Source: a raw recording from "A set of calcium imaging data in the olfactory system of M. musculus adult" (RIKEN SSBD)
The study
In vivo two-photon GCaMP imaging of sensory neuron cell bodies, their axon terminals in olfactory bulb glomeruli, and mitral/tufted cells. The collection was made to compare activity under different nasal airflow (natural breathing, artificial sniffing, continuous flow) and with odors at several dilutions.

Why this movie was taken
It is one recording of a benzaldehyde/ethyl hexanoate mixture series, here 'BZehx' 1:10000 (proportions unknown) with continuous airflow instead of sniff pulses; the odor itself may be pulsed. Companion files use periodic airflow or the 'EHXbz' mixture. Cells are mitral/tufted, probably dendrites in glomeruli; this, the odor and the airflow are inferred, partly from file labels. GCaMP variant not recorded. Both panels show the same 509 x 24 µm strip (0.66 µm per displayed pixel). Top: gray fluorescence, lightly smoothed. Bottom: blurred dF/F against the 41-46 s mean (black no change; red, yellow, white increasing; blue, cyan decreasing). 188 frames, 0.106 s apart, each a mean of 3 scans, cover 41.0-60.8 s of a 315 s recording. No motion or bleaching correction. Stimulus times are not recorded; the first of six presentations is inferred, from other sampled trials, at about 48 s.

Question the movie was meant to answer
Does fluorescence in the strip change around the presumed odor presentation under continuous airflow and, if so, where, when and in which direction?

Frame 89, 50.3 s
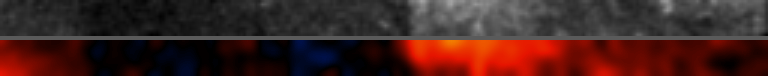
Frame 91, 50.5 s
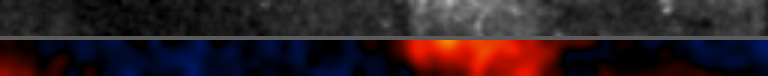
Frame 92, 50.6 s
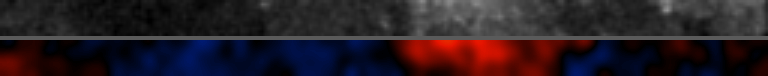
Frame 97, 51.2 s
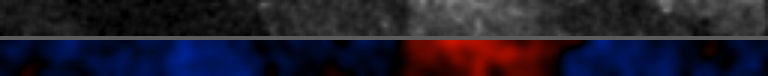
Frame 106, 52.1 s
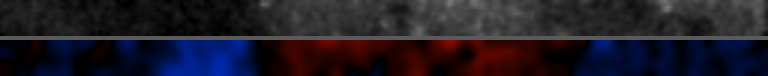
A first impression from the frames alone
Post-response undershoot is confined to the strongly driven core and is absent from the longest-responding glomerulus. Seen: the zone about 12-16% below baseline at 51.7-53.4 s closely matches the width of the most strongly excited core at 48.9 s. It shares the same sharp border with the bursting zone, and the weaker graded flank is much less affected. The central glomerulus responded strongly and far longer, yet winds down to about baseline, with only later shallow dips. Inference: if the undershoot were simply a consequence of prior calcium load (after-hyperpolarization, calcium buffering, indicator kinetics), the central zone should show it most. The dissociation favours a glomerulus-specific cause, such as a post-odor pause in that receptor's tonic or airflow-driven axonal input, or targeted inhibition. The zone's steadiness before the odor suggests it had tonic calcium to lose. Continuing central activity could mask an undershoot there.

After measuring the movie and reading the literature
One glomerulus goes quiet after its odor response
After a brief odor, one input module of a mouse's smell centre dropped below its resting brightness in four of four recordings, and in the two with artificial sniffs it nearly stopped following them for three to four sniffs while a strongly responding neighbour kept following.

No test of cause could be run: there are no axon-terminal movies, drugs or airflow-off controls, and only one of six presentations per recording. What follows concerns one field of one mouse.

Mitral/tufted dendrites in a glomerulus are active even without odor, because moving air drives sensory neurons. The first reader saw one glomerulus fall below its starting brightness after an odor response while a longer-responding neighbour did not, and argued against past calcium load as the cause.

The dip is real: -0.109 dF/F in this movie, far outside pre-odor fluctuation, matching the excited core in width, and present in four of four movies. It is not confined to the core. The right zone and the graded flank undershoot in four of four as well, less deeply, and within each glomerulus depth follows response.

The central glomerulus stays above baseline in the same window in four of four. Its prolonged activity could hide a dip until about 54 s. Later, a core-sized dip added to its trace would be obvious in both continuous-flow movies and is not there; a smaller or faster one could have been missed.

The companions with artificial sniffs tell more. In two of two, the core follows every sniff before odor; afterwards this modulation falls to 8-20% for three cycles and takes about four seconds to recover. The far-right zone stays near normal and the central one is enlarged at first, so air was still moving. The unclipped colour panel and the gray panel agree.

From baselines that differ about twofold, the core falls to 0.022-0.031 gray units in four of four, and its drop is largest where the odor response was smallest. That is expected if ongoing activity is silenced, and opposite to a simple calcium-load effect. But this is four points, confounded with airflow mode, near display black, and the right zone shows neither the inversion nor the floor. Far-right and central zones are sniff-modulated too, so having activity to lose is not enough.

I conclude that this glomerulus probably loses ongoing, sniff-following activity. Adapted sensory neurons, local inhibition and intrinsic after-hyperpolarization all remain open; dips in GCaMP are visible only when resting activity is high. The nearest paper opened, Ogg and colleagues, attributes weaker glomerular responses after long odor exposure to sensory-neuron adaptation. What is left as new is the brief, glomerulus-specific loss of odor-free sniff following. The probable source, Iwata et al. 2017, could not be read and may plot it; ten searches are not exhaustive.

The decisive test is axon-terminal imaging in the same glomerulus under the same sniffs: if terminals also stop following airflow the loss is peripheral or presynaptic; if they continue, it is made in the bulb.

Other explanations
1. Calcium extrusion, buffering or indicator kinetics after load: against, central has the largest load (a lower bound: 6% of its gray and 11-19% of its dF/F pixels saturate) and no undershoot at 54-57 s; core depth is inverse to load in four movies; core sniff modulation collapses in 2/2. For: within-glomerulus correlation in 4/4, and a right zone without inversion. About 10%.
2. Masking of a central undershoot: cannot be excluded before about 54 s, when central sniff peaks are enlarged. Afterwards a core-sized dip would have shown in 2 of 2 continuous movies, but a smaller or faster one could have ended by then. The central glomerulus may simply be more sensitive to residual odor. As explanation of the whole dissociation, about 20%.
3. Glomerular or granule-cell inhibition: fits zone specificity and graded loss (right zone 0.40-0.87, flank 0.33-0.5 over 50.8-52.1 s). About 22%.
4. Intrinsic after-hyperpolarization or depolarization block: fits, but must spare central. About 15%.
5. Haemodynamic darkening: against, size of the drop, loss of modulation, none in strongly active central. Under 5%.
6. Motion, focus, bleaching: against, local, reversible, 4/4. About 1%.
7. Airflow stopped: against, far-right cycles normal in 2/2. About 1%.

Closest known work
Nearest opened: PMC4585128 (Ogg 2015): glomerular GCaMP2 responses habituate for minutes after 30-s odor; nerve-stimulated responses are spared, so sensory-neuron adaptation is blamed. Same: odor history lowers glomerular drive. Left as new here: a drop below baseline and near-loss of odor-free sniff modulation for seconds after a brief odor, in one glomerulus and not its neighbour.
PMC3027679 (opened, passages): odor-free nasal airflow drives respiration-related mitral/tufted activity; with continuous flow mitral cells fire continuously (its ref. 17). No post-odor silence found.
PMC6597857 (opened, passages): GCaMP shows suppression only when preodor activity is high; transients after odor reflect incomplete clearance. Supports the tonic-activity and residual-odor readings; not this event.
PMC7378796 (airflow locking), PMC6397952 (concentration-change coding), PMC7335155 (inhibitory OSN responses): opened, passages, no post-odor pause found.
PMC5719977, PMC3610170, PMC5179112, PMC8127944: opened, passages, no match found. PMC4219419, PMC5517565: search words not found. PMC4299258 (receptor-dependent mechanosensitivity): not accessible.

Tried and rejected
First colour decoding (blue anchor 215 rather than (0,60,255)) saturated the deepest dips; replaced in a check, so dF/F values of checks are superseded while gray-panel values stand. Whole-strip load-undershoot correlation (rho +0.12 to +0.35) mixes zones of opposite sign. Later central dips rejected as post-odor effects. Load inversion tested in the right zone and NOT found there, so it is claimed for the core only. Could clipping, averaging or excerpting make the result? Clipping: no, the dF/F panel agrees. The 3-scan mean and blur leave pre-odor cycles at full size and cannot remove them selectively from one zone. Excerpting one presentation of six with a 5-s baseline cannot make the local collapse, but leaves within-recording repeatability untested. Movie 19 could not be opened. Rebound of core sniff amplitude (1.28x in movie 22, 1.09x in 24) is not claimed.

